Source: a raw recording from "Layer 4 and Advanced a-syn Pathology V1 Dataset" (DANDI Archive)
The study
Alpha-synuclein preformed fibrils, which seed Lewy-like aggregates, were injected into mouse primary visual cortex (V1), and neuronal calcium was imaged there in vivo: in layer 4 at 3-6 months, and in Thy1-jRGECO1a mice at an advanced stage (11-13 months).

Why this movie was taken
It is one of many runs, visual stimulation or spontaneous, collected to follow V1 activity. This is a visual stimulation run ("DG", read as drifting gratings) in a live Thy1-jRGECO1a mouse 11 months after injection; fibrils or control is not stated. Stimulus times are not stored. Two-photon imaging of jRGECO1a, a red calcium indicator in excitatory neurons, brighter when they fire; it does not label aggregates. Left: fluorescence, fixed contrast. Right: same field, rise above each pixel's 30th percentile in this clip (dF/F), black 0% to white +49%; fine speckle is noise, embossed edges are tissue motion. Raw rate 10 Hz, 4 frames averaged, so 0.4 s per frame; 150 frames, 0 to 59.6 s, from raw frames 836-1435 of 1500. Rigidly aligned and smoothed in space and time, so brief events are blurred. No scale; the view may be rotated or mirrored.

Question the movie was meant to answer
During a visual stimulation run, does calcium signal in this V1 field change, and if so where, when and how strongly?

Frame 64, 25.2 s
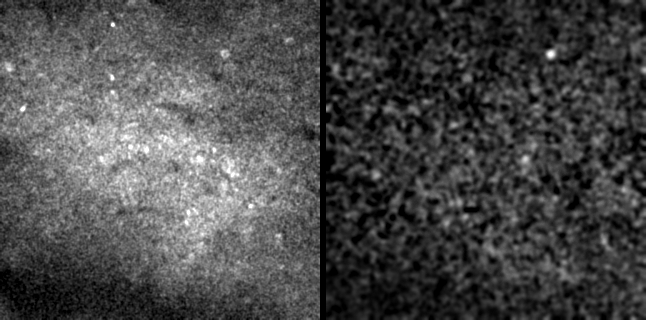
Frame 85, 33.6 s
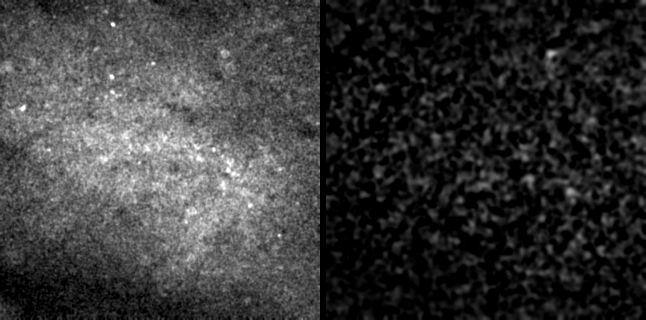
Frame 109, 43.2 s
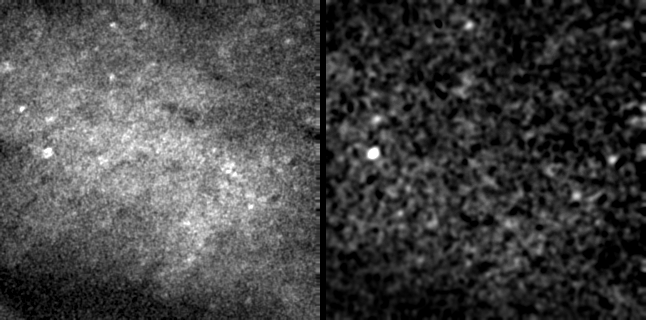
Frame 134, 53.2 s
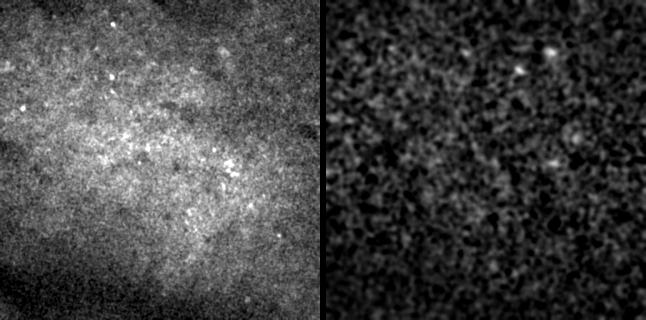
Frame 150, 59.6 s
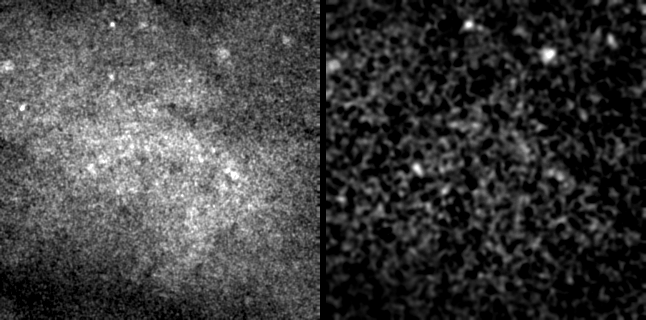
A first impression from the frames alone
The same scattered set of structures brightens at both off-beat events, about 15 s apart. Seen: at 44.0 s, just after the tissue movement, and again at 59.6 s, four widely separated structures stand out at apparently the same places. The edge profile and upper spot also stand out at 20.4 s, close to the slight loss of punctum sharpness noted at 20.0 s. The rhythmic neuron joins at 59.6 s but not at 44.0 s. Inference: this could be an ensemble recruited by movement or arousal rather than by the gratings, or a repeated small depth shift that brings the same structures into focus. The puncta were already sharp again at 44.0 s, which weakly favours calcium. The notes mention some members but not the repeated pattern.

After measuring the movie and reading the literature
Same few spots brighten together twice off-beat
At about 44 and 60 seconds, between the main four-second pulses, the same four scattered spots in a mouse's visual cortex brightened together; three of the four look more like real cell activity than a focus shift, but the cause is untested and such recurring groups are ordinary there.

The first reader saw four scattered structures brighten together twice. They do, 4 of 4 in 2 of 2 events: by 28-37% at 44.0 s and 26-61% at 59.2 s, against 3-4% for the field. A search blind to them ranked frames 111 and 150 as the most alike of all pairs at least 3.2 s apart. Shuffles that keep the 4 s phase rarely give two joint episodes (p=0.001 for four members; 0.03 to 0.004 without the edge profile), though members were chosen from these events. Automatic detection finds other recurring pairs but not this set, and members also fire apart. At 20 s only two of four take part.

Processing could contribute. Four-frame averaging and temporal smoothing blur timing and could merge transients up to about a second apart; the last frame is less smoothed and noisier; rigid alignment leaves local displacement; the 60 s excerpt cuts off the second event. It is a single plane, so an axial shift is possible. Frame 149 already shows three members, so the endpoint alone is not the cause.

Is it firing or focus? No depth stack exists to decide. Puncta are blurred at 42.4-43.2 s but sharp at 44.0 s, when the right and central members peak. Local shift and nearby sharpness fail to predict 3 of 4 members; the edge profile fails this control. Outside the events, blurred frames lack the set. Yet distant static puncta take a similar pattern at 111 and 150 (top 2.6%), which favours a repeated displacement, and the link to the 20 s event weakens after motion regression. I hold calcium in three structures at about 65%.

Is it independent of the gratings? Not shown. Patterns recur at multiples of 4 s in 4 of 4 grating runs and 0 of 2 spontaneous runs. The events are 15.6 s apart, near one phase, so 'off-beat' may be an offset or differently tuned response. No similar pattern appears 32 s before either. The rhythmic neuron 'joins' after a missed beat near 57.6 s, perhaps a delayed beat.

Movement or arousal is an untested trigger: motion leads one event clearly, the other slightly.

Recurring co-active pairs exceed chance in 4 of 5 other movies, and V1 ensembles and locomotion-recruited excitatory cells are published. No source paper was found, and injection status is unstated. The joint brightening is real; its cause is open and its novelty low.

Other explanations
1. Repeated small axial shift (about 25%). For: similar puncta pattern at 111/150 and 52/149, similar right-side displacement, known V1 artefact (PMC7318612). Against: sharp puncta at 44.0 s, failed displacement prediction for B, C, D, no matching dimmings between events 2 and 3, no set at other blurred frames. A depth stack would decide; none exists.

2. Grating response (a direction, an offset or a late phase), about 25% as trigger; compatible with calcium. For: patterns in 4 of 4 grating runs recur at multiples of 4 s with a peak at 32 s, in 0 of 2 spontaneous runs; the events are 15.6 s apart and the partial one about 23.6 s before 44.0 s, so all lie near one phase. 'Off-beat' therefore does not mean stimulus-independent. Against: no similar pattern 32 s before either event (-0.001, 0.012) or 16 s before 44.0 s (0.012); the recurrence survives shuffles that keep the 4 s phase. Stimulus order is unknown and cells may be unreliable.

3. Chance alignment of independent transients (about 10%). For: two full events only, members also fire apart, automatic detection did not pick this set as a recurring pair. Against: top-ranked frame pair, shuffles.

4. Endpoint-smoothing artefact: rejected as the sole cause, because frame 149 shows B, C and D; for A in event 3 it cannot be excluded (z 1.2 at 149, 2.3 at 150).

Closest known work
PMC8376248 (passages opened), nearest: co-active layer 2/3 groups in awake mouse visual cortex, spontaneous and evoked, tested against circular shifts, some neurons correlated with locomotion. Same: recurring co-active sets in V1, same kind of null. Differs: GCaMP, many events over days, no fibrils. Left as new: only this instance, in an 11-month jRGECO1a mouse of unstated treatment.

PMC8643497 (passages opened): nine months after striatal fibril seeding, S1 neurons respond more to whisking and correlate more during whisking, not at rest. Same: fibril model, awake imaging, movement-linked synchrony. Differs: S1, controls and behaviour recorded.

PMC5030095 (passages opened): 47% of excitatory V1 cells locomotion-responsive during visual stimulation. Same: a subset recruited by movement. Differs: running measured.

PMC7318612 (passages opened): axial movement makes small V1 structures brighten falsely; the published form of the focus rival.

PMC6181368 (passages opened): lysosomal indicator accumulation in Thy1-jRGECO1a lines, a possible source of the static puncta (inference).

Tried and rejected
Lateral shift as the cause: matched-displacement frames mostly lack the rise. Endpoint smoothing as sole cause: frame 149 shows three members. Pixelwise regression on shifts, field correlation, mean and puncta contrast: explains 10-36% of member variance; C and D keep residual z 3.0-4.8 at 111 and 149-150 and B 2.9-4.7, A 0.0-0.4 at 149-150; event 2-3 similarity 0.060 (top 0.2%), event 1-2 0.012 (not significant). Strict 16 or 32 s repeat: not seen. Large synchronous burst: not above chance. Withdrawn from my first version: the automatic-pair result in a check as support for this set, because the pairs are other spots. A first registration script failed and was replaced.

